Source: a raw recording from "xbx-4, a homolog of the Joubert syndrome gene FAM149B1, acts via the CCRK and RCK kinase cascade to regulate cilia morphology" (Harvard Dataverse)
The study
The authors film GFP-tagged XBX-4 in sensory cilia of live worms, wild type or mutant for dyf-18 (the worm CCRK kinase), in AWA, amphid and phasmid neurons. Recordings were collected to make kymographs and measure particle velocities where possible. The deposit includes recordings the authors used and ones they filed as not moving or discarded, so movement should not be assumed.

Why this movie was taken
It is one of several wild-type AWA recordings. It shows the head, imaged at the cilia of the AWA olfactory neuron. Grey is XBX-4::GFP, expressed from a gpa-4-derived AWA promoter (promoter and tag order inferred from the file name); dendrites and tissue autofluorescence may also appear. Single plane, one channel (488 nm), 512 x 512 px, 0.133 µm per pixel; 238 frames, 0.302 s apart, 0 to 71.6 s. Each frame averages 3 raw frames taken 100.7 ms apart, which can blur fast events. Lightly smoothed, fixed contrast, gamma 0.68; bright spots may clip; no bleach correction. Probably motion-aligned before deposit, so shifting black borders and whole-image jumps or rotations can be artefacts. No stimulus is recorded; age, immobilisation and body orientation are unknown.

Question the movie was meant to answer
Where is XBX-4::GFP in wild-type AWA cilia, and does any of it move along them, and if so how fast and in which direction?

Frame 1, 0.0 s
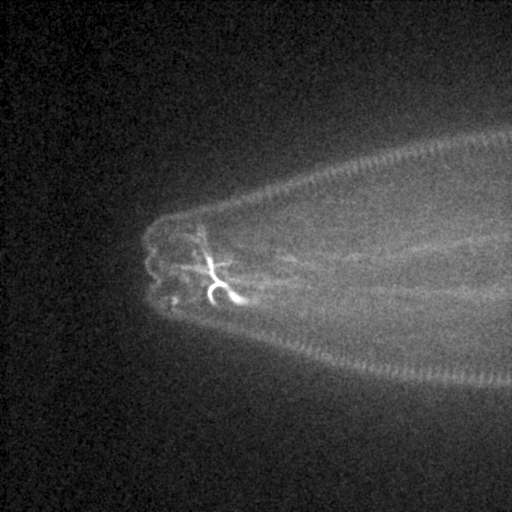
The AWA olfactory neuron, one of a left-right pair, sends a dendrite to the nose, where it ends in a cilium that fans into fine branches within the amphid sheath glia. This cilium carries odorant receptors such as ODR-10, which detects diacetyl. In worm cilia generally, kinesin-2 motors carry intraflagellar transport trains from base to tip and dynein returns them, while the kinase DYF-18 helps regulate ciliary length and transport. The recording asks whether XBX-4, whose human homolog is mutated in Joubert syndrome, rides along these branches or stays put.

At the start, XBX-4::GFP is concentrated at the dendritic ending and in the cilium. A swelling on the posterior side, probably the ciliary base and periciliary region, narrows into a stalk that splits into a hooked branch and a longer one crossing the head for roughly 10 µm in all, with fainter side branches reaching toward the lips. XBX-4 therefore enters the branches rather than being confined to the base, although clipping prevents comparing amounts between base and stalk. The weak streaks behind could be dendrites or autofluorescent tissue; the ridged cuticle marks the body wall. One frame cannot reveal transport.

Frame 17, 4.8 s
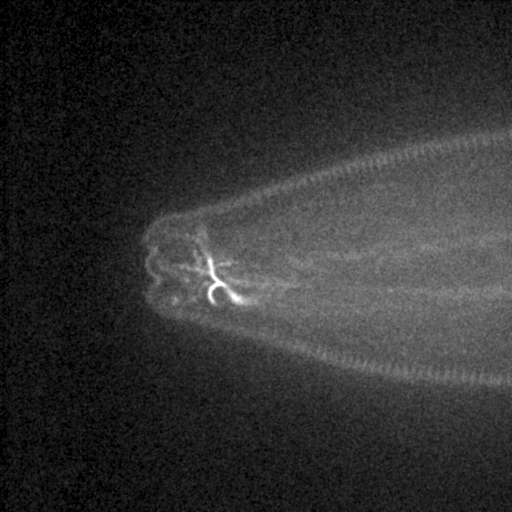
The AWA cilium keeps both its architecture and its XBX-4 distribution over these five seconds. The hooked branch, the longer branch and the faint side branches hold their positions relative to the base, and XBX-4::GFP still fills them, so any exchange of protein leaves the overall pattern unchanged.

No single XBX-4 particle can be followed, but faint brightness fluctuations along the inner branches tend to shift outward at about 1 µm/s. This is a weak sign of transport from base toward tip, because these branches are nearly saturated and closely spaced trains would be hard to separate. The rate falls in the range of anterograde intraflagellar transport in worm cilia, roughly 0.75 to 1.3 µm/s [PMC3112216].

The base, the outer part of the longer branch and the spot near the lip dim modestly, as does the surrounding tissue. This shared loss fits bleaching, perhaps with a slight focus change, better than XBX-4 leaving the cilium. A tail behind the base is somewhat clearer, probably the distal dendrite coming into focus. The streaks farther back vary in patchiness without a consistent direction, so they give no evidence of dendritic transport.

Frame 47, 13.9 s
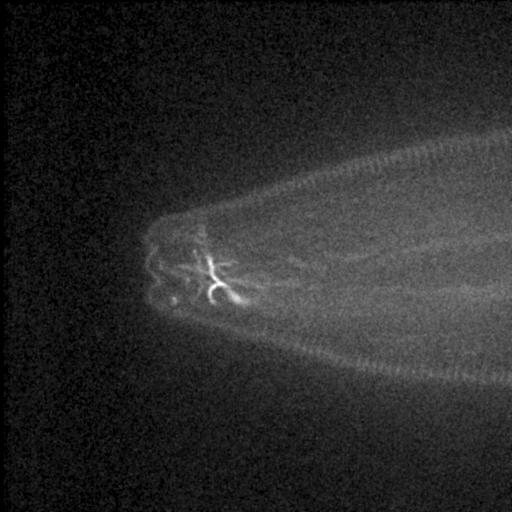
The AWA cilium holds XBX-4 in a steady distribution for another nine seconds. The swollen base, the hook, the longer branch and the fine side branches all keep their positions and their XBX-4::GFP, with no branch growing, retracting or emptying. Any loading and return of XBX-4 must therefore roughly balance, or much of the protein is retained along the branches.

The base and both main branches are dimmer, as is the surrounding head tissue, so bleaching remains the simplest cause. The base has also softened and the tail behind it has faded, while the spot near the lip is slightly crisper. This uneven change suggests a small focus shift on top of bleaching, rather than XBX-4 redistributing.

Within the stalk and the inner longer branch, small fluctuations of XBX-4::GFP again shift outward at about 1 µm/s. The signal is faint against the bright standing pool, so it supports some outward transport without giving particles that can be counted. Farther back, patches on the presumed dendrites appear and fade without advancing consistently, giving no evidence of directed transport there.

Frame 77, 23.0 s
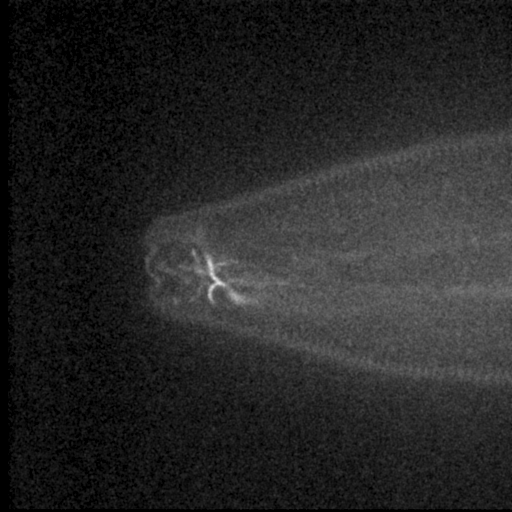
The AWA cilium keeps the same branching pattern, but some XBX-4 now shows outward movement through it. A faint pulse of XBX-4::GFP leaves the stalk at about 16.5 s and passes the junction, advancing roughly 2.5 µm in under 3 s, or 0.9 to 1.0 µm/s. It can be traced into both the hook and the inner longer branch, so it may contain more than one train. This speed lies between the typical middle- and distal-segment rates of kinesin-2-driven transport, about 0.75 and 1.2 to 1.3 µm/s in other worm cilia [PMC3112216], which makes XBX-4 a likely cargo of anterograde trains. No return movement stands out.

The standing XBX-4::GFP dims along all these parts, and the base and stalk fade more than the inner longer branch. The base could be losing XBX-4, but a fine side branch beside the longer one sharpens while the lip spot, the cuticle ridges and one presumed dendrite blur or fade, so bleaching plus a further focus shift or slight head tilt is more likely. With less saturation, the junction and inner branches now look brighter than the base, which supports substantial XBX-4 inside the cilium itself, although the base is probably partly out of focus.

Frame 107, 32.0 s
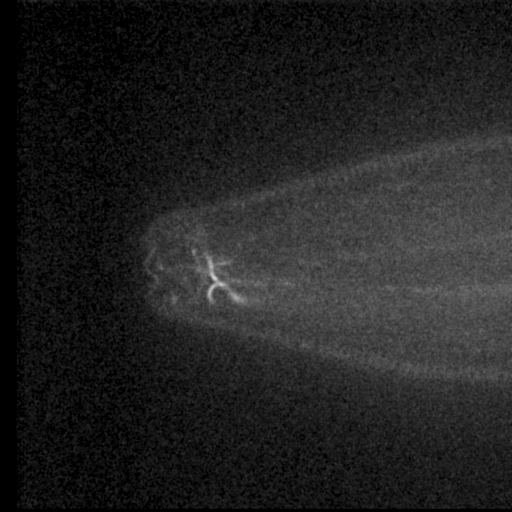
The AWA cilium keeps its form and a large standing pool of XBX-4, while a smaller part of that XBX-4 continues to travel outward. Fluctuations of XBX-4::GFP shift from the stalk into the branches; the clearest, about 26 to 28 s, covers roughly 3 µm toward the hook at about 1.1 µm/s, faint against the pool it crosses. Outward movement is also detectable along the inner longer branch. No inward movement rises above the noise.

The outer part of the longer branch now dims most, while the base holds up better and looks a little more compact. This weakens the idea that the base was selectively losing XBX-4. Surrounding tissue also dims and the cuticle ridges soften, so bleaching with a small tilt or focus change remains the likelier explanation.

A thin process running back from near the junction looks narrower and beaded. It could be a posteriorly directed ciliary branch or a dendrite at another depth. Its beads do not advance consistently, so they may be noise or uneven focus rather than cargo.

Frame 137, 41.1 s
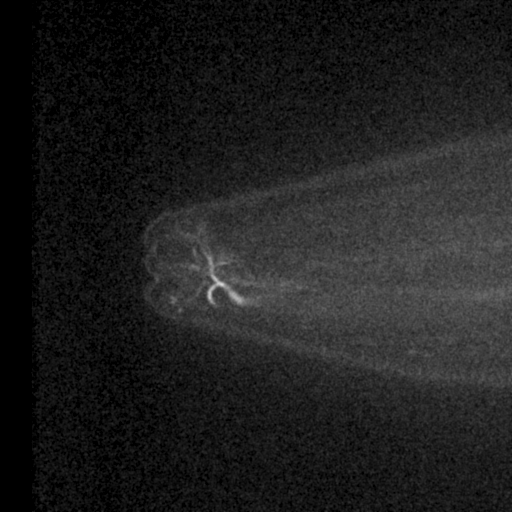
The AWA cilium still holds XBX-4 along its stalk and branches, and outward transport continues while the part of the head in focus changes. From about 36.5 to 39.4 s a faint pulse of XBX-4::GFP moves out along the inner longer branch at about 0.8 µm/s, close to the middle-segment rate of anterograde trains in other worm cilia [PMC3112216]. No matching return is detected.

By 41.1 s the base is longer, crisper and brighter and the hook recovers, while the inner longer branch thins and dims and its outermost part begins to reappear. Fine processes toward the lips and the nose outline sharpen together as the body-wall ridges soften. This joint change, mostly in the last two seconds, points to the head tilting or shifting in depth, not to branches growing or XBX-4 moving inward. The base's recovery also argues against lasting loss of XBX-4 from it. Some of the faint lip network may be cuticle autofluorescence rather than ciliary branches.

The thin posterior process repeatedly brightens near its far end, about 9 µm behind the junction, without that spot advancing. It is therefore probably a fixed patch rather than travelling cargo.

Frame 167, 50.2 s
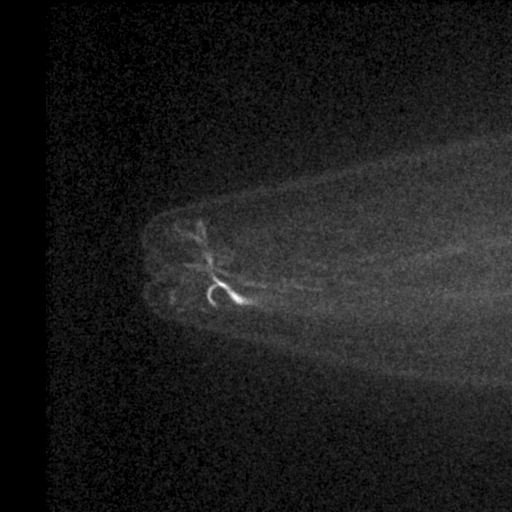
The AWA cilium keeps its branch plan and keeps sending XBX-4 outward, while the changing focal depth shows where XBX-4 lies in different parts of it. Faint pulses of XBX-4::GFP advance along the hook around 41 to 43 s and from the stalk to just past the junction around 48 to 50 s, both at about 0.9 µm/s, and no return is detected.

The base becomes compact and brighter within about a second near 46 to 47 s, despite continued bleaching, as the hook and the stretch of the longer branch just past the hook junction fade. The fork at its outer end becomes clearer. XBX-4 accumulating at the base could explain the first change, but not why the far fork sharpens, the nose outline softens and a presumed dendrite emerges farther back. A tilt or depth shift of the head explains them together, and shows that XBX-4 occupies the outer fork. The jump is also far more abrupt than the moving pulses would produce.

The thin posterior process can now be traced to about 14 µm behind the junction and appears to meet the longer branch. This favours a posteriorly directed ciliary branch, though an overlapping dendrite at another depth could look the same. Its segments become visible without a steady advance.

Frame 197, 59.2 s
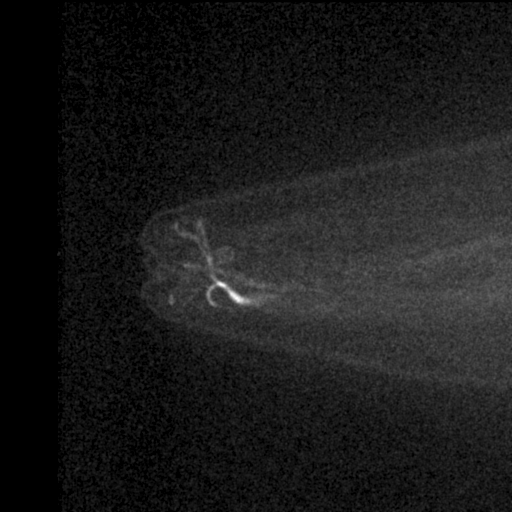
The AWA cilium keeps XBX-4 out to its finest visible branches, and the outer fork is now resolved better than before. Its two arms, each roughly 3 µm long, are thin and continuous by 59.2 s, with XBX-4::GFP along both. They occupied the same positions when blurred, so they came into focus rather than grew. At about 52.9 s the base brightens by roughly a quarter and the hook dims within a single 0.3 s step, which is too sudden and too widespread for protein transport and marks another jump in depth.

Against this standing pattern, XBX-4 still moves outward. Around 55 to 57 s a faint pulse advances more than 2 µm from the junction along the longer branch at about 0.9 µm/s, and another climbs the stalk at about 0.8 µm/s by 59 s. No inward run is detected on the main branches.

The lip spot and notched lip outline sharpen too, while the thin posterior process softens into a smooth arc. The process still seems to leave the longer branch at the same place, modestly supporting a ciliary branch over an overlapping dendrite. Behind the base, a tail extends about 4 µm, probably the distal dendrite. A faint rounded patch beside the longer branch gains an edge; it could be a looped branch or surrounding tissue.

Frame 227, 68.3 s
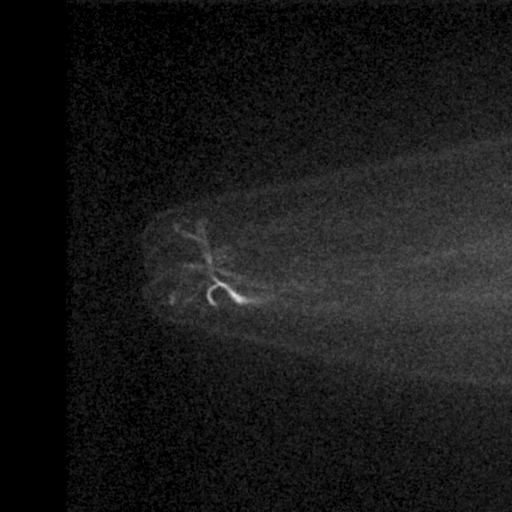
The AWA cilium shows its clearest XBX-4 transport here. From about 60.4 to 63.5 s a bright pulse of XBX-4::GFP leaves the stalk, reaches the junction and continues outward; it can be traced along the hook at about 0.9 µm/s and into the inner longer branch at about 0.7 µm/s, so it probably contains more than one train. These speeds fit kinesin-2-driven anterograde transport. On the fine side branch toward the lips, faint spots instead move toward its junction with the longer branch at about 0.7 µm/s. That could be dynein-driven return, but it is slower than the roughly 1.1 to 1.35 µm/s retrograde rates measured in other worm cilia [PMC3112216], and the branch is dim, so I hold it loosely.

Most visible XBX-4 nevertheless stays in the base, stalk, hook and outer fork. The fork's lip-side arm stays traceable while its other arm softens and the lip outline blurs, so depth still explains these differences better than remodelling. A small bright patch on the longer branch near the side-branch junction flickers, clearest around 63.7 s, but stays put; the two outer arms run side by side into it, which favours overlapping branches over a travelling train. The rounded patch beside this branch breaks into faint, short streaks, making a single looped branch less likely.

Around 62 to 64 s the tail behind the base appears longer and curves toward the thin posterior process, renewing the possibility that part of that process is dendrite.

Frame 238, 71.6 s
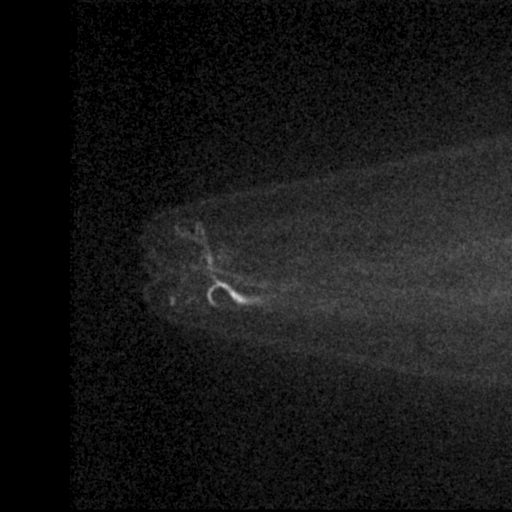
The AWA cilium keeps XBX-4 in its base, stalk, hook and outer fork to the end of the recording, with no branch visibly growing or retracting. The fork's lip-side arm and the side branches toward the lips fade, while the other arm's tip looks doubled. It was already faintly double from about 47 s, so this is probably two fine terminal branches or a small loop that was there before, not new branching.

The XBX-4::GFP patch on the longer branch near the side-branch junction varies in brightness without advancing, supporting overlapping membranes or a local pool. No XBX-4 run stands out in these last three seconds. They are too short and dim to tell whether transport has paused, because a typical train would need most of that time to cross one branch.

Overall, the movie shows two populations of XBX-4: a large standing pool throughout much of the branched cilium, and a smaller moving fraction that travels outward from the base at about 0.7 to 1.1 µm/s.

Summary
The AWA neuron detects odorants through a branched cilium at the end of its dendrite in the nose. In worm cilia generally, kinesin-2 and dynein carry cargo outward and back. At 0 s, XBX-4::GFP fills the swollen ciliary base, the stalk, a hooked branch and a longer branch with fine side branches. From 0 to 32 s these parts keep their arrangement while they and the surrounding tissue dim, fitting bleaching plus small focus changes. The base recovers by 41 s, then brightens abruptly near 46.5 s and again at 52.9 s as the hook and inner longer branch fade, and the outer fork resolves into two XBX-4-containing arms. Cuticle and lip features change focus too, and alignment borders suggest the head drifted about 9 µm, so depth shifts explain this better than growth or redistribution. Against this standing pool, faint XBX-4 pulses travel outward from the stalk into both main branches from early on, clearest at 60 to 63.5 s. By 71.6 s the same main branches remain. XBX-4 is thus partly a retained or exchanging pool and partly moving cargo.

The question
Location is clear: XBX-4::GFP occupies the probable ciliary base and periciliary region, stalk, hook and longer branch (0 s), and reaches the outer fork (59.2 s). Early clipping and changing focus prevent a reliable comparison of amounts. Some XBX-4 does move. Along the stalk, hook and inner longer branch, fluctuations shift outward in every stretch of the recording except the short, dim last three seconds, at about 0.9 to 1.0 µm/s overall; single runs span about 0.7 to 1.1 µm/s, for example near 16.5 to 19.4 s and 60.4 to 63.5 s. Dimmer runs are individually close to the noise, so the direction and typical speed are firmer than any particle count. These rates sit around and between the anterograde middle- and distal-segment rates in other worm cilia, about 0.75 and 1.2 to 1.3 µm/s [PMC3112216]. No inward movement was established on the main branches, although weak return trains, below roughly 15% of the local signal, would be missed. One dim side branch toward the lips shows possible inward movement at about 0.7 µm/s late on. Nothing convincing moves in the posterior streaks. Another wild-type AWA cilium shows similar outward movement, at about 1.0 µm/s.

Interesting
1. The clearest pulse passes from the stalk into both the hook and the longer branch. Trains may be shared between branches at the junction; in AWA the nine axonemal microtubules segregate haphazardly into the branches [PMC3965213], so each branch could receive its own trains. Confidence is moderate for the movement and low for the sharing. Faster imaging with a second IFT marker would test it.

2. XBX-4 keeps a fixed bright patch near a side-branch junction, clearest around 63.7 s, where the two outer arms appear to run side by side. Overlapping membranes are the simplest reading, a local pool the alternative. A co-expressed membrane marker would show whether XBX-4 is enriched, and FRAP whether it exchanges.

3. A thin process extends backward, traceable to about 14 µm behind the junction at 50.2 s and apparently meeting the longer branch at 59.2 s. It could be a posteriorly directed ciliary branch carrying XBX-4, or a dendrite, perhaps of the other AWA, at another depth. Confidence is low to moderate. Z-stacks with a transition-zone marker and single-neuron labelling would separate them.

